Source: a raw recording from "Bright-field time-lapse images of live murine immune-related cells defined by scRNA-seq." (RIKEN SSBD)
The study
The depositors filmed single live mouse cells in bright field (Nikon Ti2-E, 20x objective), then isolated each with an automated cell picker and assigned its type by single-cell RNA sequencing. One set covers three cell lines; the other, which includes this file, covers primary peripheral blood mononuclear cells (CD4+ T, CD8+ T and B cells).

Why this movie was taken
It is one recording of many, made to pair live images with sequencing-defined cell types; it was not chosen for any event and may be uneventful. It shows one primary CD8+ T cell. No treatment, stimulus or control is recorded; medium, temperature and substrate are unknown. Greyscale is optical contrast in one focal plane and depends on focus; there is no reporter. 30 frames, 1 min apart, 0 to 29 min. The field is 32 x 32 µm, enlarged 4x (0.08 µm per pixel as shown; original sampling 0.32 µm), with fixed contrast and no frames dropped or averaged. The crop appears to be re-centred on the cell in each frame (inferred), so travel across the dish cannot be read, and neighbours or debris may shift with the crop.

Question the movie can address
What do the shape, outline and internal contrast of this cell do over 29 minutes, if anything?

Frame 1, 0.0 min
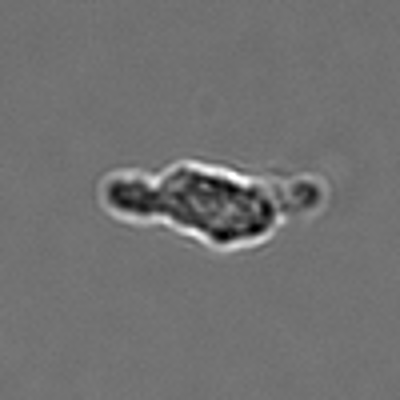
A CD8+ T cell in blood is a small lymphocyte that patrols for peptide on MHC class I. In other work, resting ones are near-spherical, about 6-7 µm across, with a nucleus nearly filling the cell inside a thin cytoplasmic rim. Cortical actin and myosin II set the outline: actin polymerisation pushes a front outward, while contraction squeezes the rear into a knob-like uropod or drives blebs where membrane detaches from cortex. Such shapes can turn over within minutes, so one-minute sampling should catch remodelling, though not fast bleb cycles. With no recorded stimulus, the movie asks what this cell does on its own, and re-centring hides any migration.

The cell is already far from round. Its body, about 9 by 6 µm with angular edges, narrows at a neck into a blunt lobe about 4 µm long, so the cortex is probably polarised. That lobe could be a uropod, a leading protrusion or a large bleb; one frame cannot give direction. The mottled interior is probably mostly nucleus, but refraction in bright field does not separate it from cytoplasm. At the opposite end sits a round body of about 2-3 µm, perhaps a tethered piece of the cell, or a platelet or debris. The sharp, continuous outline suggests an intact membrane, but does not prove viability.

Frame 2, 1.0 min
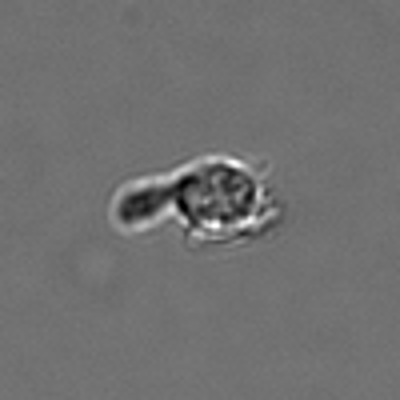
The T cell is actively remodelling its cortex: within one minute the angular body has rounded into a compact oval about 6-7 µm across, while the lobe persists, now about 5 µm long and bent at the neck. This is the "hand-mirror" shape that polarised lymphocytes take in other work. Along one flank and the end opposite the lobe, the cell now carries thin, low-contrast folds, probably actin-driven ruffles or a thin lamella. Thin membrane at one end and a thick, stable knob at the other favour a uropod held by myosin II contraction, and weaken the bleb reading, since most blebs retract within a minute or two. Direction of travel is still unproven.

The rounder, mottled interior is probably the nucleus relaxing as squeezing eases, although a focus shift or cell rotation could contribute. The separate round body is no longer distinct; it may have been drawn into the folds, detached, or left the focal plane.

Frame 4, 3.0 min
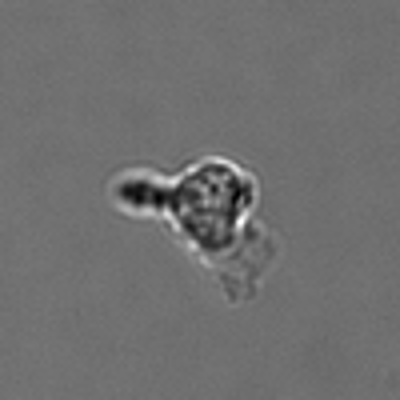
The T cell is extending a broad, thin sheet opposite its knob and then redirecting it, which strengthens the reading of a front-rear polarised cell with a uropod behind. At 2 min the cell was stretched along one axis: a constricted knob, a tapered body about 8-9 µm long, and a smooth, faint fan reaching about 4 µm beyond it. Such a thin, organelle-poor sheet is probably a lamellipodium, pushed out by Arp2/3-branched actin; the folds at 1 min were probably an earlier or partly folded version of it.

By 3 min the sheet lies roughly 40° off the old axis with a ragged, mottled edge, and the body has shortened and widened into a wedge pointing toward it. The front has probably retracted on one side while growing on the other, steering the cell and drawing the nucleus along. The knob keeps both its place and its length, about 4 µm, so the rear seems more persistent than the front. Actual turning or travel remains unproven.

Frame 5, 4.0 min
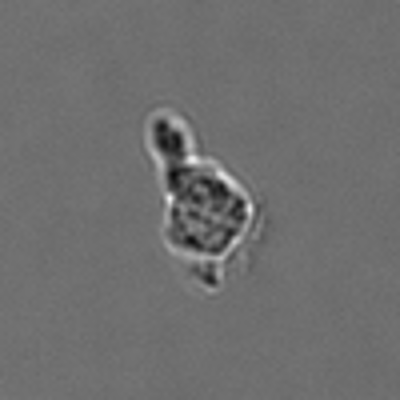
The T cell has swung its rear behind the front it was building, so the two ends are again nearly opposite. The knob, still about 4-5 µm long, has moved through roughly 60° and now lies opposite the direction the sheet took at 3 min. This fits a turning polarised lymphocyte: the front picks a direction first, then tension through the cortex pulls the uropod into line. Whole-cell rotation on a loose attachment may contribute, but the front remnant shifted less than the knob, so it is probably not the full explanation.

Meanwhile, the broad sheet has largely gone, leaving a pointed tag about 2 µm long and faint folds along the adjoining flank. The body has become a broader, angular polygon about 7 by 8 µm. Actin in the sheet has probably disassembled or retracted; the body may also have advanced into part of it, which re-centring would hide. The lamella thus turns over within a minute or two, while the knob endures.

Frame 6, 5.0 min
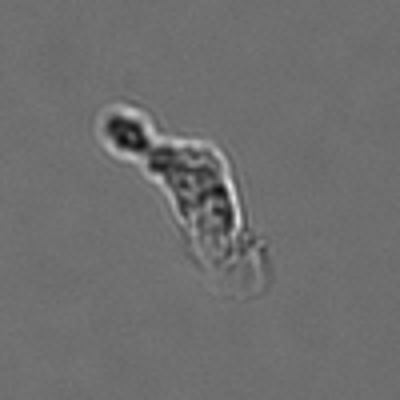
The T cell is pushing out a front again: after the contracted shape at 4 min it has stretched to about 19 µm end to end, from roughly 15 µm. A thin, rounded sheet, probably a new actin-driven lamellipodium, reaches about 3-4 µm past the body opposite the knob. It lies toward the flank that carried faint folds, so it may have grown from them rather than from the pointed tag, which is no longer distinct.

The body has narrowed to about 4-5 µm and fades in contrast toward the sheet, so the cell probably thins and flattens there while thicker contents, including the nucleus, remain farther back. Cortical squeezing or pull from an attached front could both elongate the nucleus.

The knob persists behind a tighter neck but has swung roughly 30° back toward where it lay at 3 min. The front moved in the same sense by about 25°, so the two ends stay nearly opposite and the cell is only slightly bent at the neck; partial whole-cell rotation could account for much of this. Sheet, loss and renewed sheet suggest repeated protrusion and retraction.

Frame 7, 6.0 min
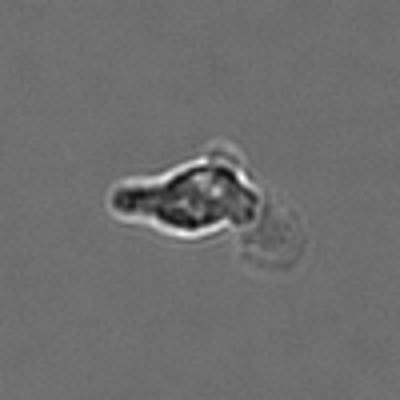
The T cell is contracting its thick body while keeping a thin front extended. It shortens from about 19 to 17 µm end to end, and the body regathers into a spindle about 8 by 5 µm with a sharper, higher-contrast rim. Thin contents that tapered into the sheet at 5 min have probably been drawn back or thickened by cortical myosin II, although a focus shift could sharpen the rim too.

The sheet, still about 4-5 µm across with a curved edge, now meets the body at an abrupt step. It has either lasted a minute or been rebuilt in place. A second, smaller fold rises from one flank near the front, possibly a competing protrusion.

The tight neck has opened, so the knob now runs smoothly into the body as a tapered tail. This supports a uropod continuous with the cell and weakens the bleb reading further. Knob, body and sheet all swung the same way, the knob and body by roughly 35-50° but the sheet by only about 25°, so whole-cell rotation probably contributes while the front lags, perhaps because it is attached or partly rebuilt.

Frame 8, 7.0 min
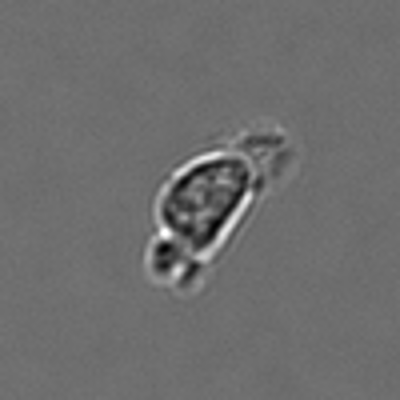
The T cell is gathering its rear into a compact knob while rebuilding its front. The tapered tail from 6 min has shortened to about 3 µm behind a sharp notch, so the open neck was transient. Cortical myosin II probably pinched the neck and drove tail contents forward. The knob now looks split into two lobes, perhaps folded membrane or a small bleb beside it, though a tilted uropod could look similar.

The spindle has become a smooth oval about 9 by 5-6 µm with an evenly mottled interior, as if the nucleus were less squeezed. Beyond its far end, the sheet has given way to ragged, branching folds reaching about 4 µm, suggesting ruffling or several small protrusions.

Knob and front both swung the same way by roughly 60-70°, which favours whole-cell rotation again. Alternatively, the small flank fold at 6 min enlarged into the new front as the old sheet retracted; it is no longer separate, and one-minute sampling cannot decide.

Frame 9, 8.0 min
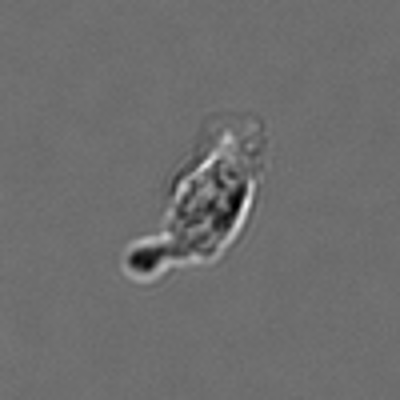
The T cell is bending: it re-extends its rear while moving its thin front to a new sector. Knob and front have swung in opposite directions, each by roughly 25-30°, so rigid rotation alone cannot explain this step; local remodelling of the cortex must contribute. The two-lobed knob has become one smooth bulb on a short neck, about 4 µm long, with no separate second lobe. The lobes were therefore probably a transient fold or a tilted uropod, although a small bleb could have retracted unseen.

The oval body has become an angular wedge about 9-10 by 6 µm. Its strong rim survives along the convex flank but breaks up toward the front and opposite flank, where a faint sheet and narrow fold lie outside it. The cell is probably thinning there as actin pushes membrane outward, and the coarser interior could reflect a deformed nucleus and shifted organelles. Focus may contribute, though the knob stays crisp.

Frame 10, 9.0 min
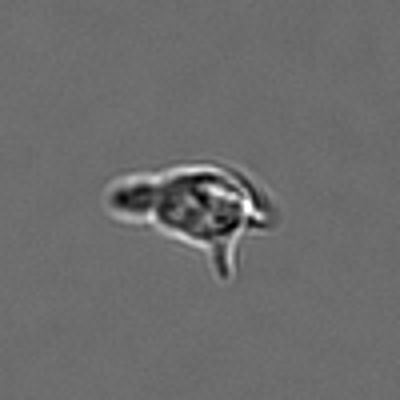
The T cell is pulling in its broad front and putting out a narrow finger instead, so protrusion has become split and less clearly polar. The ragged sheet is gone; a small pointed flap, about 2 µm long, projects opposite the knob and joins a thin fold along one flank. Beside it, a new blunt finger about 3 µm long extends from the other flank. It could be an actin-driven pseudopod or a remnant held at an adhesion while the sheet retracted; its smooth, tapering base fits either.

The cell shortens from about 16 to 13 µm and the body regathers into an oval about 7-8 by 6 µm with a nearly continuous rim, consistent with cortical contraction. The bright internal streak running into the flap is probably folded membrane.

The knob, about 4 µm long, now has a wider neck and softer edge, perhaps partly from tilt or focus. Knob and front swung the same way, roughly 40° and 85°, so rotation probably contributed alongside remodelling. The knob could instead have narrowed into the finger while a new lobe formed, but this is less likely.

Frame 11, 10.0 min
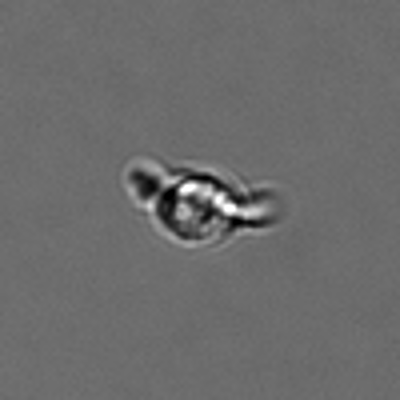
The T cell resolves its split protrusion in favour of one front: the narrow finger is gone within a minute, while the flap opposite the knob has grown into a single process about 3-4 µm long and 2-3 µm wide. Such brief competition between protrusions is common in migrating leukocytes. The finger probably retracted, although it could have swung sideways and merged with the flap. The new process has two defined edges, a bright centre and a fading tip, so it may be a curled or folded sheet rather than a flat lamella.

The body rounds further, to about 6-6.5 by 6 µm, consistent with continued cortical contraction. Its stronger internal contrast fits a thicker cell, but the dimmer outer rim suggests that focus also changed, so the bright patches cannot be assigned to organelles.

The knob shortens to about 3 µm behind a sharper neck, probably repinched by myosin II. Knob and front swung in opposite directions, by about 25-30° and 15°, so the cell bent rather than simply rotated.

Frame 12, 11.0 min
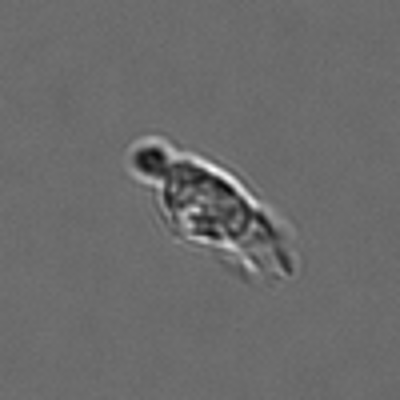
The T cell has lengthened again and straightened, ending the rounding seen at 9–10 min. It stretches from about 13 to 16 µm, its body becoming a tapered oval of about 8–9 by 5–6 µm. The narrow front process has opened into a thin sheet about 4–5 µm long and 3 µm wide, with two stronger edges flanking a pale centre. This supports the curled-sheet reading at 10 min: actin growth probably spread and flattened the sheet while its margins stayed folded or thick.

A dark curved boundary separates the mottled body from the sheet, probably marking where the nucleus and other thick contents stop. The interior is finer and lower in contrast, consistent with a flatter cell, though focus also changed.

The knob persists, now a rounder bulb behind a short neck. Knob and front swung the same way, by about 10° and 35–40°, so rotation alone cannot explain the step; the front moved more and now lies nearly opposite the knob.

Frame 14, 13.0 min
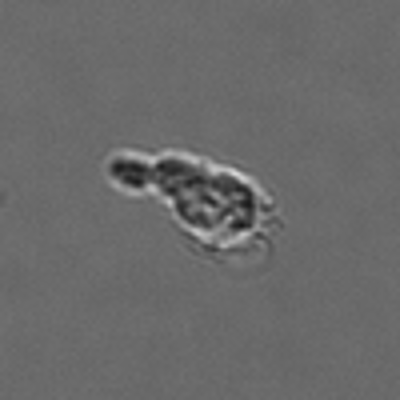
The T cell runs through another contraction–extension cycle, rebuilding its front within two minutes. By 12 min the sheet had collapsed into a narrow, high-contrast spike about 3 µm long and the body had rounded to about 6 µm, shortening the cell from about 16 to 13 µm. The knob meanwhile lengthened to about 5 µm and tilted, so contraction of the body probably squeezed cytoplasm rearward as the sheet folded.

By 13 min the spike is gone; a faint, curved sheet reaches about 2–3 µm past one front flank, with small ruffles beside it. Actin is probably driving protrusion across a broader arc, without one dominant direction.

The body is now a pear about 9 µm long, with a narrow rear shoulder between the knob's neck and a shallow waist. Cortical myosin II may be squeezing it at both places, with the nucleus deforming inside. Lymphocytes in other work can crawl through a stationary constriction, but re-centring prevents testing that here; a fold or tilt could also make the waist.

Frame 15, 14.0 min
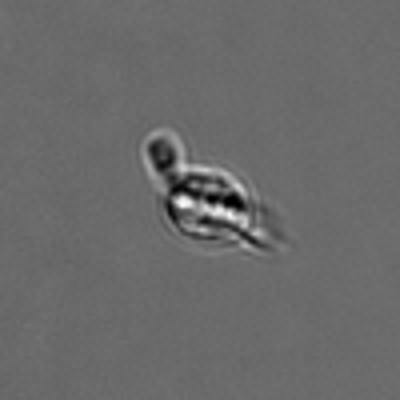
The T cell contracts again: the waist and rear shoulder vanish and the pear becomes a compact oval about 7 by 6 µm. The knob stays about 4 µm long on its short neck, so the shoulder's contents were probably drawn forward into the body, perhaps by cortical myosin II, rather than squeezed into the rear. The waist was thus transient, whether a true constriction, a fold or a tilt.

The curved sheet and its ruffles have given way to a narrow, dark-centred process about 3-4 µm long, with a fainter flap beside it. Its dark line runs back across the body, suggesting that the retracting sheet pleated or rolled up, much like the spike at 12 min. The strong lengthwise bands inside could be further folds over a thicker cell, but fringes around the outline show that focus or height also changed, so they cannot be assigned to nucleus or organelles.

The knob swung roughly 35-50°, whereas the process lies within the broad arc already occupied by the sheet and ruffles. The rear therefore turned more than the front here, bending the cell at its neck; local remodelling contributed, not rotation alone.

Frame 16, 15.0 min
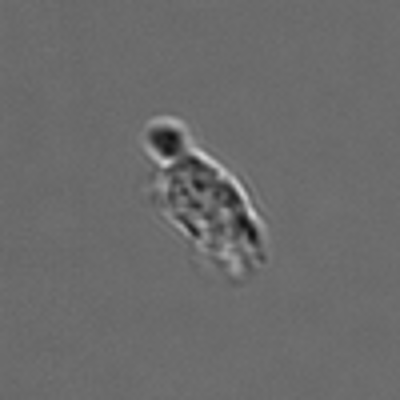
The T cell re-spreads from its contracted, folded state and straightens. End-to-end length barely changes, at about 14-15 µm, but the body grows from about 7 by 6 to 10 by 5-6 µm as the narrow process and its flap disappear. Renewed actin growth has probably unrolled the pleated front, letting thicker contents spread into it. Its ragged end, with short prongs and a fading rim, fits this better than simple retraction.

The lengthwise bands are replaced by fine mottling, so they were transient folds or optical effects of a thicker cell rather than stable internal structures; focus may have changed too. A faint flap also appears on the rear flank beside the knob, so thin membrane is not confined to the front.

The knob shortens to about 3 µm and rounds up close against the body, perhaps under myosin II tension. It hardly turns, while the front swings roughly 35° and the body axis follows by about 15°, bringing knob and body into line. Here the front and body moved relative to a stationary rear, which rotation alone cannot explain.

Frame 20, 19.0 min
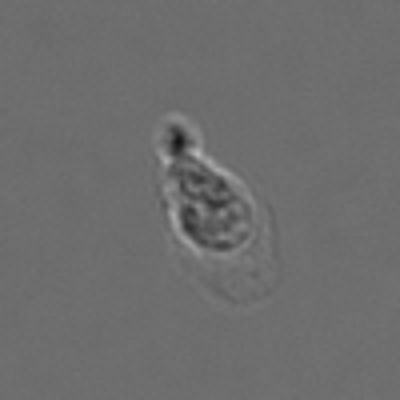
The T cell keeps a thin front through this interval while steering it across a wide arc. The sheet reached about 5 µm to one side at 16 min, swung roughly 45-65° by 17 min as a ragged skirt, moved about 40° farther at 18 min, then returned by a similar amount. The knob shifted about 20-30° per minute, and at 17 and 19 min it turned against the sheet, so whole-cell rotation cannot explain this steering; local actin growth and retraction must have shifted the front. One-minute sampling cannot tell a sweeping lamellipodium from serial replacement.

The body followed: it bent and, at 18 min, indented on the concave flank, with a narrower lobe of thick contents pointing into the sheet. Cortical contraction probably squeezed cytoplasm, perhaps part of the nucleus, forward.

By 19 min the indentation has gone. An egg-shaped body about 8 by 6 µm sits behind a smooth, curved sheet about 4-5 µm long that also wraps one flank, consistent with firmer spreading. The softer, haloed knob may be lifting off the substrate, as uropods often do, though focus could explain it.

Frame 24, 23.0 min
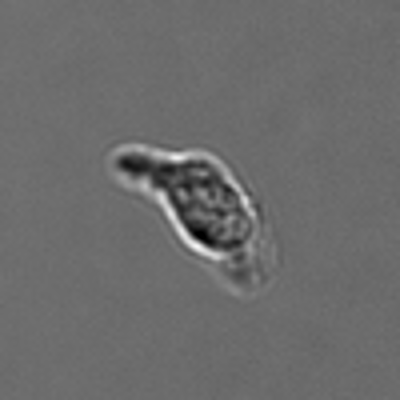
The T cell's smooth sheet does not hold: by 20 min it has crumpled into separate lobed ruffles, so the firmer spreading inferred at 19 min was brief at best. In other cells, lamellipodia that adhere poorly fold up and back in this way. The knob's neck opens fully too, leaving a tapered stub about 3 µm long, and by 21 min the cell is comma-shaped, with a rounded, thick-rimmed lobe at the front. Cortical contraction on the concave flank probably pushed contents into this lobe, although curled membrane could look similar.

At 22 min the cell straightens behind a new fan about 8 µm wide, then by 23 min this becomes a narrower sheet about 3 µm long. Front and body swing together by roughly 65-70° and back by about 40°, while the knob turns in the same sense by about 40° and then 20°. Whole-cell rotation probably contributes to both swings, with the rear lagging and the front reshaped locally. From the stub the rear regains a knob about 4-5 µm long. The broad halo along it and the body suggests a thick, perhaps raised rear, though focus may contribute.

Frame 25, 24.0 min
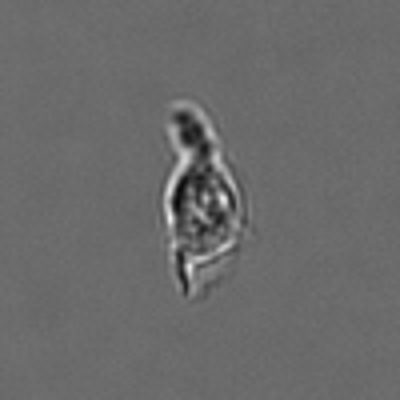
The T cell keeps its polarity while turning largely as a unit and reorganising its front. Knob, body and sheet all swing the same way, by roughly 50°, 40° and 35°, so whole-cell rotation explains more of this step than of most earlier ones. The extra turn at the knob leaves rear and front nearly opposite, perhaps as cortical tension pulls the uropod into line.

End-to-end length stays near 16 µm, so this is not another strong contraction. The smooth, rounded sheet has become a thin triangular flap with one margin drawn into a straight, high-contrast ridge about 4 µm long. That margin has probably pleated or rolled, as at 12 and 14 min, although a strand held taut at an adhesion could look similar. A sharp oblique step now separates flap from body, probably marking where the nucleus and other thick contents stop. The knob remains about 4-5 µm long, its beaded interior perhaps reflecting packed organelles or focus.

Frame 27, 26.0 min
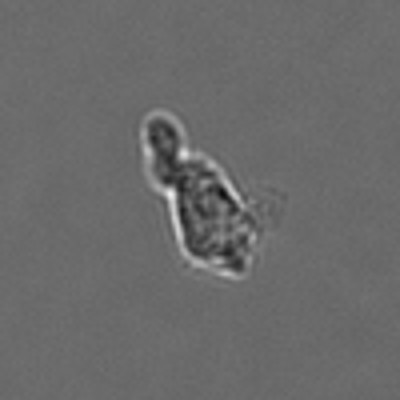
The T cell most likely changes its front by serial replacement here, with a small protrusion on one flank supplanting a larger one on the other. At 25 min the taut flap has become a ragged cluster of ruffles about 4 µm long on one front flank, while a flap only about 1 µm high rises on the opposite side; the smooth, thick-rimmed end of the body lies between them. By 26 min the ruffles are gone and a very faint sheet reaches about 3 µm from the side of the small flap. The front's direction has jumped by more than 100° while the knob turned by only about 10° or less, too little for rotation to account for the exchange. Arp2/3-driven growth probably shifted sides as the older ruffles collapsed, although an unseen sweep remains possible.

The body changes from a pear to a blunt wedge about 10 by 5-6 µm, its thick contents ending in an angular corner near the new sheet. The knob lengthens to about 6 µm and gains a second bulge at its base, perhaps where cortical contraction squeezed cytoplasm rearward, or a tilted fold.

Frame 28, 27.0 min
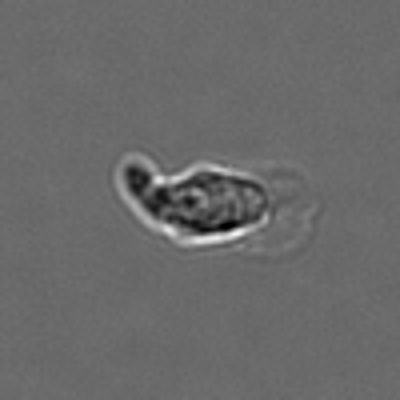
The T cell commits to the front it had started on one flank: the faint sheet widens into a fan about 7-8 µm across and 4 µm long, and the body turns to point into it. The sheet's direction changes by only about 10°, while the body axis swings roughly 45-50° and the knob about 35-40°, so rigid rotation cannot explain the step. This supports the steering order suggested at 4 min: actin growth sets a direction first, then cortical tension, perhaps with adhesion under the sheet, brings the nucleus-bearing body and uropod into line.

The angular corner is gone; thick contents now form a smooth spindle about 9 by 5-6 µm with a rounded front, stopping sharply at the thin sheet. The knob's basal bulge has merged into a continuous outer curve, leaving a notch on one side only. Its contents probably flowed forward as the neck opened, although a tilted fold could have flattened. The rear remains bent.

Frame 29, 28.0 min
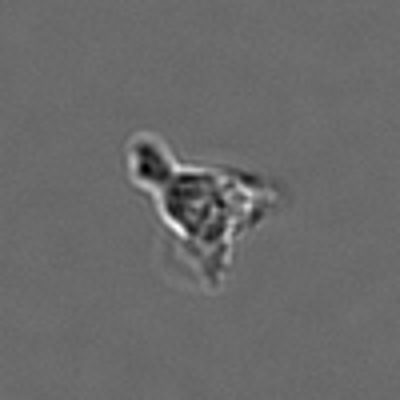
The T cell abandons the single front it seemed to commit to at 27 min: the fan collapses into folds and protrusion splits between two sites roughly 90° apart. One short tag, about 2 µm long, persists near the old direction. The other is a tapered, ridged process about 4 µm long on the adjoining flank, with a faint thin sheet along its rear-facing side. The fan probably lost adhesion or actin support and crumpled, while new actin growth began at the flank, though its lower edge could also have swept there as it folded.

The spindle shortens into a compact body about 5-6 µm across, consistent with cortical contraction, and the cell shrinks from about 16 to 14 µm. High-contrast folds replace the smooth front boundary, so nucleus and pleated membrane cannot be separated there.

The knob, about 4 µm long, now sits behind a neck pinched on both sides, where myosin II has probably tightened again. Its own axis hardly turns, so rotation does not explain the split front.

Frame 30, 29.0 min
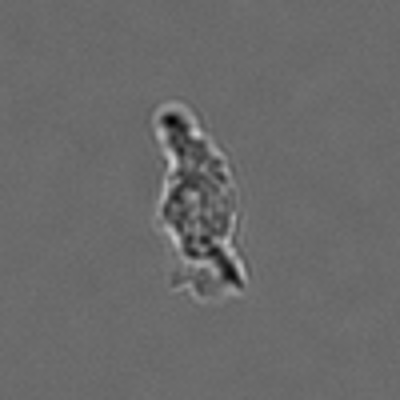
The T cell resolves its split front in favour of the flank process and straightens behind it. The short tag near the old direction is gone, while a ragged thin sheet about 3 µm long, bordered by a straight, high-contrast ridge nearly 4 µm long, now lies close to where the flank process was. The knob swings roughly 35° to come nearly opposite, supporting the order seen at 27 min: front first, then uropod. Alternatively, the tag swept round to become the ridge during partial rotation.

The compact body re-extends to about 9 by 5-6 µm and the cell to about 16 µm. The pinched neck opens into a broad shoulder, so cortical myosin II tension has probably eased there, letting contents spread along the cell. Fine mottling replaces the folds, consistent with flattening or a focus change.

Across 29 minutes, the rear thus persisted as a recognisable knob while thin fronts were repeatedly lost and rebuilt. This suggests a motile, polarised cell, but re-centring leaves actual migration unproven.

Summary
This CD8+ T cell behaves as a polarised lymphocyte with a durable rear and a short-lived front. A knob about 3-6 µm long, probably a uropod held by cortical myosin II, was recognisable throughout, although its neck opened into a tapered tail at 6 min, a short stub at 20 min and a broad shoulder at 29 min. Opposite it, thin sheets, probably Arp2/3-driven lamellipodia, repeatedly grew, folded and were replaced within one to a few minutes: a faint fan at 6 min, a sheet with stronger edges at 11 min, a narrower sheet at 23 min and a ragged, ridged one at 29 min. The front typically turned about 35° per minute and the knob about 20°.

The thick body, probably mostly nucleus, alternated between stretched (the cell about 19 µm end to end at 5 min) and compact (about 13-14 µm at 9-10 and 12 min), consistent with cycles of contraction and re-extension. Protrusion sometimes split (9, 28 min), then resolved to one front. At 3-4 and 26-27 min the front changed direction before the knob realigned, but this order did not hold across the movie. The outline stayed continuous, with no visible division or fragmentation.

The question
The movie answers the question clearly for shape and outline: the cell is never a resting sphere, and its thin front remodels almost every minute while the knob persists (0, 6, 11, 23 and 29 min). It answers only partly for internal contrast. The interior shifts between mottling, lengthwise bands and folds (14-15, 28-29 min), but thickness, rotation and focus could each contribute, so nucleus and organelles cannot be separated. Actin and myosin roles are inferred from shape. Re-centring hides travel, and one-minute sampling misses fast steps. Of three other CD8+ T cells in the dataset, two stayed near-round apart from brief elongations and one kept changing shape, so sustained polarity is not universal here; whether it is spontaneous or induced cannot be told.

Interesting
1. The front seems to steer before the rear at single steps (3-4, 26-27, 28-29 min), but not as a rule. Over all 29 steps the knob showed no consistent turn toward the side opposite the front (r about 0.2), whereas front and knob tended to turn the same way within the same minute (r about 0.5), as whole-cell rotation or coordinated turning would give. Confidence that the front leads is low. Imaging F-actin and myosin II every few seconds in uncropped fields, with and without Arp2/3 or ROCK inhibition, would test the order.

2. Smooth sheets often collapse into ridges or ruffles (11-12, 13-14, 19-20, 23-24, 27-28 min). Weak adhesion may let them pleat. Collapse is clear, its cause is uncertain. Comparing sheet lifetime on ICAM-1 and non-adhesive surfaces, with interference reflection microscopy and integrin blockade, would test this.

3. The body repeatedly waists, indents or bulges (13, 18, 21 min), perhaps as cortical contraction squeezes the nucleus forward. Confidence is low, because folds or tilt could look similar. A live DNA dye with fast 3D imaging, with and without myosin II inhibition, would show whether the nucleus deforms.

